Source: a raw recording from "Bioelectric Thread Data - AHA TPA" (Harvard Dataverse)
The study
The authors make fibrin threads seeded with human iPSC-derived cardiomyocytes (WTC-GCaMP6f line), intended to carry excitation between pieces of heart tissue. The collection tests threads in culture, between engineered tissues and sutured into a perfused rat heart.

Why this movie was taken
It is one of several repeated trials, unpaced or paced, on a single preparation, so the trials are not independent samples. Two linear engineered heart tissues (upright bars) are bridged by a thread (crossbar), day 2 of contact. Here the mould was rotated and the tissue not paced in earlier trials is stimulated; that it is now at left is inferred. Left panel: raw fluorescence (voltage dye di-4-ANEPPS, gamma 0.7). Right panel: the same view as -dF/F, 0-5%, black-purple-orange-pale yellow; bright means depolarised. The trigger recorded 8 pulses, first at 0.29 s, then every 1.000 s; a stimulus does not imply a response. 409 frames of 20 ms (each averaged from 1 ms frames), 0-8.18 s, whole recording. Change is against a running 2 s baseline, lightly smoothed, damped in dim areas. Motion is uncorrected, so edge flicker may be movement; glow beside tissue is scattered light. Use of a contraction blocker is not recorded. Spatial scale unknown.

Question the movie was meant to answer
When one tissue is paced at 1 Hz, which parts of the preparation depolarise, when, and in what relation to the stimuli?

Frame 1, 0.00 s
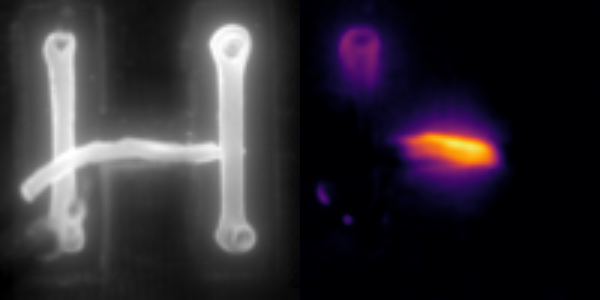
Two strips of engineered heart tissue, each looped around posts at its ends, are bridged by a fibrin thread seeded with human iPSC-derived cardiomyocytes; the thread's free end overhangs the strip at left. In coupled cardiomyocytes, sodium current drives the upstroke, calcium current helps sustain the plateau, and potassium currents repolarise the cell, while gap junctions pass current to neighbours. The thread can act as a cable only if its cells connect to one another and to each strip; after two days of contact, that coupling may be partial or absent. Pacing the strip presumed to be at left will test whether excitation crosses the thread to the other strip.

The preparation is already active 0.29 s before the first pulse, so this depolarisation is not driven by the recorded train. The voltage dye shows the thread's cells strongly depolarised between the strips, most of all toward the right-hand one, but that strip and the thread's overlap with the left strip remain dark. The left strip's upper end is weakly depolarised, perhaps starting or finishing its own beat. The activity could be a spontaneous beat, which immature iPSC cardiomyocytes often produce, or the tail of one driven by pacing that began before the recording. One frame cannot show where it began, or whether the two active regions are linked.

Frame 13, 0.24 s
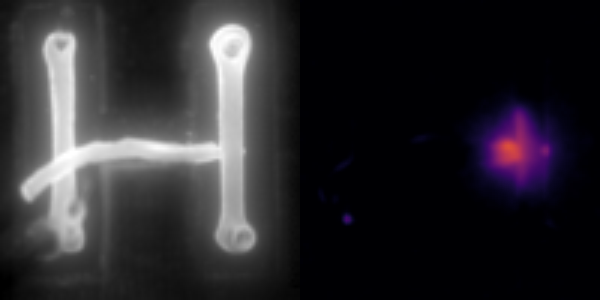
The thread's action potential travels toward the right-hand strip and is probably beginning to excite it, still before the first pulse. The thread's cells near its middle repolarise first while the depolarised front creeps to the junction by about 0.1 s, as expected if a wave passes from cell to cell, with recovery following in the same order. The right strip's response stands out from the thread's glow only at about 0.20 s, when its near edge depolarises and the signal lengthens up and down from the contact by 0.24 s. Scatter should fade with the thread, but this grows as the thread dims; contraction tugging on that edge could still contribute.

The thread's short stub beyond the strip depolarises from about 0.16 s, before the strip tissue around it. That is about when a wave moving at the bridge's own speed should get there, so the thread's cells probably carry it across the strip without pausing while the strip itself lags. The lag may reflect sparse coupling and a small thread charging a large tissue.

The left strip's upper end only fades, so it was finishing a beat; the thread's wave may have come from that strip.

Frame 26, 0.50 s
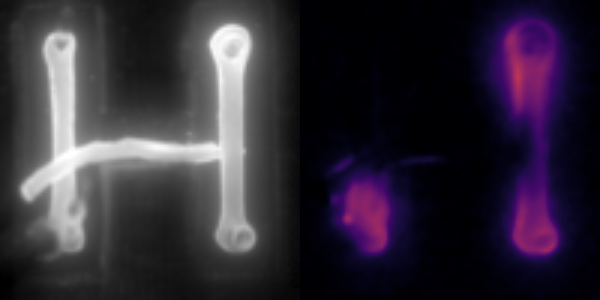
The right strip conducts the beat it received from the thread. Its cells depolarise in both directions away from the junction, reaching the lower end by about 0.42 s and entering the upper loop by 0.50 s. The front slants upward, with the thread-side edge leading, as expected if current enters there and crosses the strip's width more slowly. Recovery begins on that same edge at the contact and widens after it. This ordered spread and recovery make a conducted action potential much likelier than contraction tugging on the edge. Because the beat entered before 0.29 s, it is not a response to the first pulse.

The left strip starts a separate beat at its lower end by about 0.36 s, within roughly 70 ms of that pulse, and the front climbs to just below the thread by 0.50 s. This is probably capture by a stimulus applied near that end, although one beat cannot exclude spontaneous firing. The thread itself has not yet clearly re-excited.

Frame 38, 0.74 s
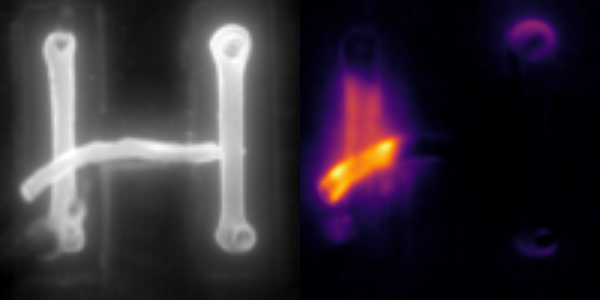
The left strip now passes its beat to the thread, so the first pulse probably captured the strip and, through it, the thread. The front seems to pause just below the thread until about 0.54 s, although the overlying thread may hide its passage. It reappears above the thread at 0.58 s and climbs steadily, with the upper loop still unexcited at 0.74 s. The thread's cells fire after the strip on either side of them: a patch at the overlap ignites by 0.66 s, then depolarisation spreads outward into the free end and along the bridge, just past the strip's edge by 0.74 s. Spread both ways from the contact fits current entering through new cell junctions there. The thread's stronger signal may reflect dye loading or cell density rather than greater voltage.

The lower left strip repolarises behind the front. The right strip recovers from its junction outward, its end loops last, and so may be excitable when this wave arrives. This strip-to-thread order supports a left-strip origin for the earlier beat.

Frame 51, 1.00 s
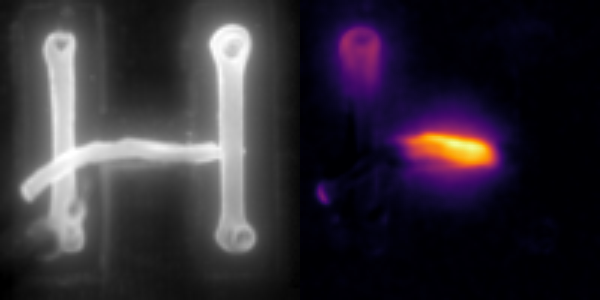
The thread conducts the left strip's beat as a travelling action potential, showing that its cells are coupled along most of the bridge. Its depolarised front advances steadily from just beyond the left strip to just short of the right strip by 1.00 s, at roughly four-fifths of the speed seen in the left strip. Such steady progress suggests each group of cells regenerates the upstroke and drives the next, since passive spread would weaken with distance.

Recovery follows activation: the thread repolarises at the overlap by about 0.92 s, then toward both ends, with the free tip last. The left strip excites its upper loop by 0.88 s and recovers upward from the thread. The right strip's loops go quiet by about 0.92 s, so its cells have probably regained excitability, but they have not yet fired.

This pattern closely resembles 0.00 s, strengthening the left-to-right origin of that earlier beat. Pacing may have begun before the recording, or a spontaneous rhythm may run near 1 Hz, which would make capture by the first pulse less certain.

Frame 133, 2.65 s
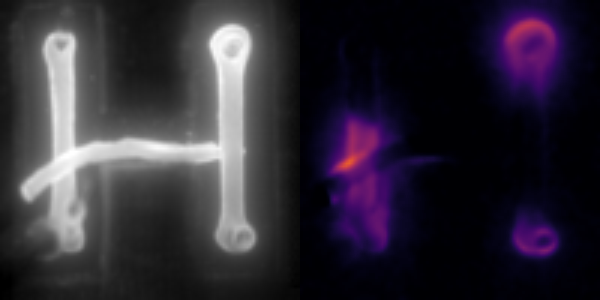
The preparation repeats the same conducted beat once per second, so each pulse probably drives the left strip, then the thread, then the right strip. The wave at the thread's far end at 1.00 s did enter the right strip, whose loops were still depolarised at 1.64 s. The next beat ignites the overlap by 1.64 s, reaches the far junction at about 2.08 s and stands out in the right strip from about 2.2 s, before spreading to its loops. At 2.65 s the tissues have returned to almost the same state as at 1.64 s. Such matching timing implies stable coupling, with cells regaining excitability before each new wave.

The right strip begins to spread the beat roughly 0.9 s after the pulse at 1.29 s, just before the next pulse; the path shows that this is slow conduction, not instant capture. The pre-0.29 s beat fits the same phase, making pacing before the recording more likely, though a spontaneous 1 Hz rhythm remains possible.

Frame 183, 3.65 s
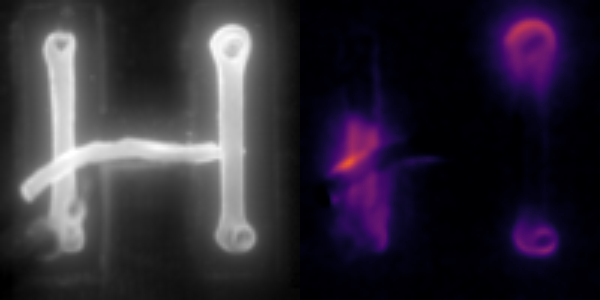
The preparation completes another one-to-one beat, and by 3.65 s its cells are almost exactly where they were a cycle earlier. The left strip's wave moves into the thread and its free end by 2.81 s, occupies the bridge at 2.99 s, and is at the right-hand junction by 3.15 s. The right strip is spreading the beat from its contact at 3.31 s, when the thread and left strip are quiet. The right strip's lower loop fires before its upper one, probably because it lies nearer the contact.

Each stretch of thread stays depolarised for only about a quarter of a second, so its cells have most of the cycle to recover excitability. That spare time probably explains why the delayed thread-to-strip handoff does not fail at 1 Hz, though faster pacing might expose it.

The left strip, quiet just after the 3.29 s pulse, is active at its lower end by 3.49 s; this repeated phase-locking further favours capture over a coincidental spontaneous rhythm.

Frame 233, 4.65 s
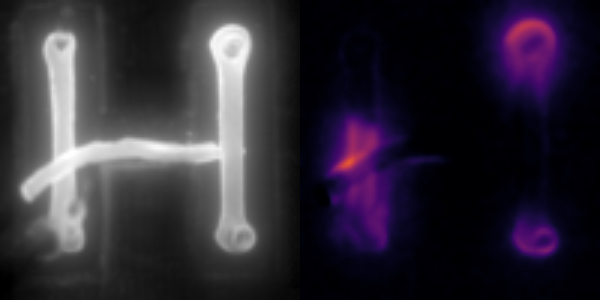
The preparation carries one more beat along the same route: by 4.65 s the strips and thread are in nearly the same state as at 3.65 s, with no sign of a dropped beat or alternation. The thread depolarises on both sides of the left strip at 3.81 s, its wave fills mid-bridge at 3.99 s and has reached the right-hand junction by 4.15 s, and the right strip is spreading from its contact at 4.31 s. Conduction has slowed very slightly: the left strip's lower end keeps a constant lag behind each pulse, but the right strip's upper loop now fires about 0.02 s later in the cycle than it did in the first.

The excitation does not turn back. The wave ends at the thread's free tip, where there is no further tissue to excite, and the bridge stays quiet at 4.49 s while the right strip is active. The thread's cells beside the junction were depolarised moments earlier, so they are probably still refractory when the right strip fires. This one-way travel therefore reflects where the beat starts; it does not show that the junction cannot conduct backwards.

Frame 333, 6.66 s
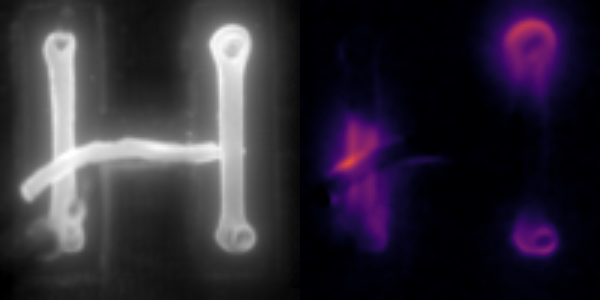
The preparation holds its one-to-one conduction through two more cycles: at 5.65 s and again at 6.66 s the left strip is feeding the overlying thread while the right strip's loops finish the preceding beat, just as at 4.65 s. The cells show no obvious loss of signal. The left strip's lower end still follows each pulse with the same lag, but the right strip's upper loop is now about 0.03 s later than in the first cycle. The lag has grown a little along both the thread and the strips, so excitability or coupling may be falling slightly everywhere rather than failing at one link.

The beat advances steadily along the bridge between 5.77 and 6.03 s, has reached the junction by 6.16 s and is only beginning to spread in the right strip at 6.28 s. This repeated handoff delay fits a fixed mismatch or sparse coupling at the contact better than progressive fatigue there. The left strip is quiet at 6.28 s, and its lower end fires by 6.42 s, following the 6.29 s pulse.

The faint line along the quiet bridge at 6.42 and 6.54 s is probably tissue movement, not early thread activation, because the main wave arrives later.

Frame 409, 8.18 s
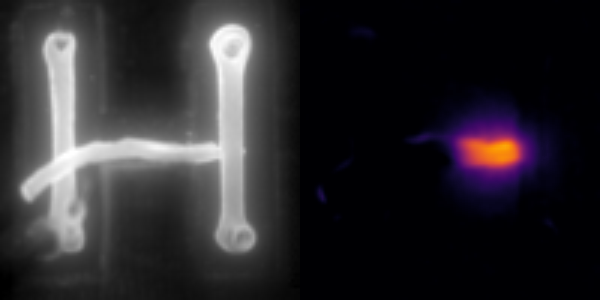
The preparation ends the recording much as it ran throughout: the left strip's beat passes into the thread and on toward the right strip, with the same timing at 8.18 s as at 7.18 s. The right strip spreads the preceding beat from its contact at 7.30 s. The left strip fires its lower end by 7.42 s, after the eighth pulse at 7.29 s, and has ignited the overlapping thread by 7.68 s. The thread's wave fills mid-bridge at 7.94 s and is at the far junction at 8.18 s, while the left strip is quiet.

The recording stops before this last beat visibly spreads in the right strip, so its handoff is unseen. The thread has worked as an active, slow cable with a repeatable delay at its far contact. The left strip's lower end reaches half its signal about 0.12 s after every one of the eight pulses, varying by only a few milliseconds, whereas the right strip's upper loop ends about 0.03 s later in the cycle than it began. Such tight locking at the start of the path strongly favours pacing as the driver, although this recording, with no change of rate or pause, cannot by itself exclude a matching spontaneous rhythm.

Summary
The cardiomyocytes of two tissue strips and the bridging thread work as one slow chain, travelled in one direction here. At 0.00 s an earlier beat already occupies the thread; it enters the right strip by about 0.20 s. After the 0.29 s pulse, the left strip fires at its lower end by 0.36 s and conducts upward. It excites the overlying thread by about 0.66 s, and the wave then spreads into the free end and along the bridge, nearing the far junction at 1.00 s. The steady advance suggests that thread cells regenerate the action potential rather than passively passing current. The right strip fires from its contact about 0.9 s after each pulse, then spreads to its loops.

The sequence repeats every second, so 2.65 and 4.65 s look nearly identical. The thread beside the right-hand junction depolarises nine times, evenly and for similar durations, with no dropped beat. Conduction slows very slightly: the right strip's upper loop fires about 0.03 s later in the cycle by the last beat, while the left strip's lower end keeps its lag. At 8.18 s the last wave is at the junction, its handoff unseen.

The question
The movie answers where and when clearly, and strongly suggests that pacing is the cause. Both strips and the thread depolarise once per cycle. The left strip's lower end begins to rise about 0.05–0.07 s after each pulse and reaches half its signal at 0.12 s, within a few milliseconds every time. The overlap fires at about 0.35 s, and the thread reaches the far junction at about 0.8 s. The right strip starts near 0.9 s and is still spreading when the next pulse arrives, so it coincides with that pulse without being directly captured by it. The beat before 0.29 s comes exactly one cycle before the next, as if pacing was already running.

Other trials on this preparation support capture. In an unpaced trial, beats were irregular, about 0.9 to 3.8 s apart, and began in the strip that is now at right, so the thread carried them the opposite way. In another trial pacing this same strip, some pulses failed, and then no beat appeared anywhere until the next pulse. A spontaneous 1 Hz rhythm is therefore unlikely.

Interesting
The thread's wave waits roughly 0.1 s before the right strip spreads it, although the thread's own stub beyond that strip fires without an evident pause. A small strand driving a large tissue loses current to many neighbours [PMC4217357]; that mismatch, or sparse gap junctions, could explain the wait. I am fairly sure of the delay, less of its cause. Faster pacing until block, connexin-43 staining and imaging on later contact days would test it.

Thread cells stay depolarised for about 0.20–0.23 s, slightly less than the 0.25 s of the right strip's loops, and give a stronger signal. They may differ in ion-channel balance or maturity, but baseline correction, motion and dye loading could contribute, so I am only moderately sure. A contraction blocker with ratiometric voltage imaging, or microelectrodes, would test it.

No extra beats appear between cycles, although this preparation beats on its own when unpaced. Pacing at 1 Hz probably outruns or suppresses those slower pacemakers; I am moderately sure. The slight slowing could reflect falling excitability at this rate, cooling or light exposure of the dye. Stopping the stimulus, then changing its rate, would test both.

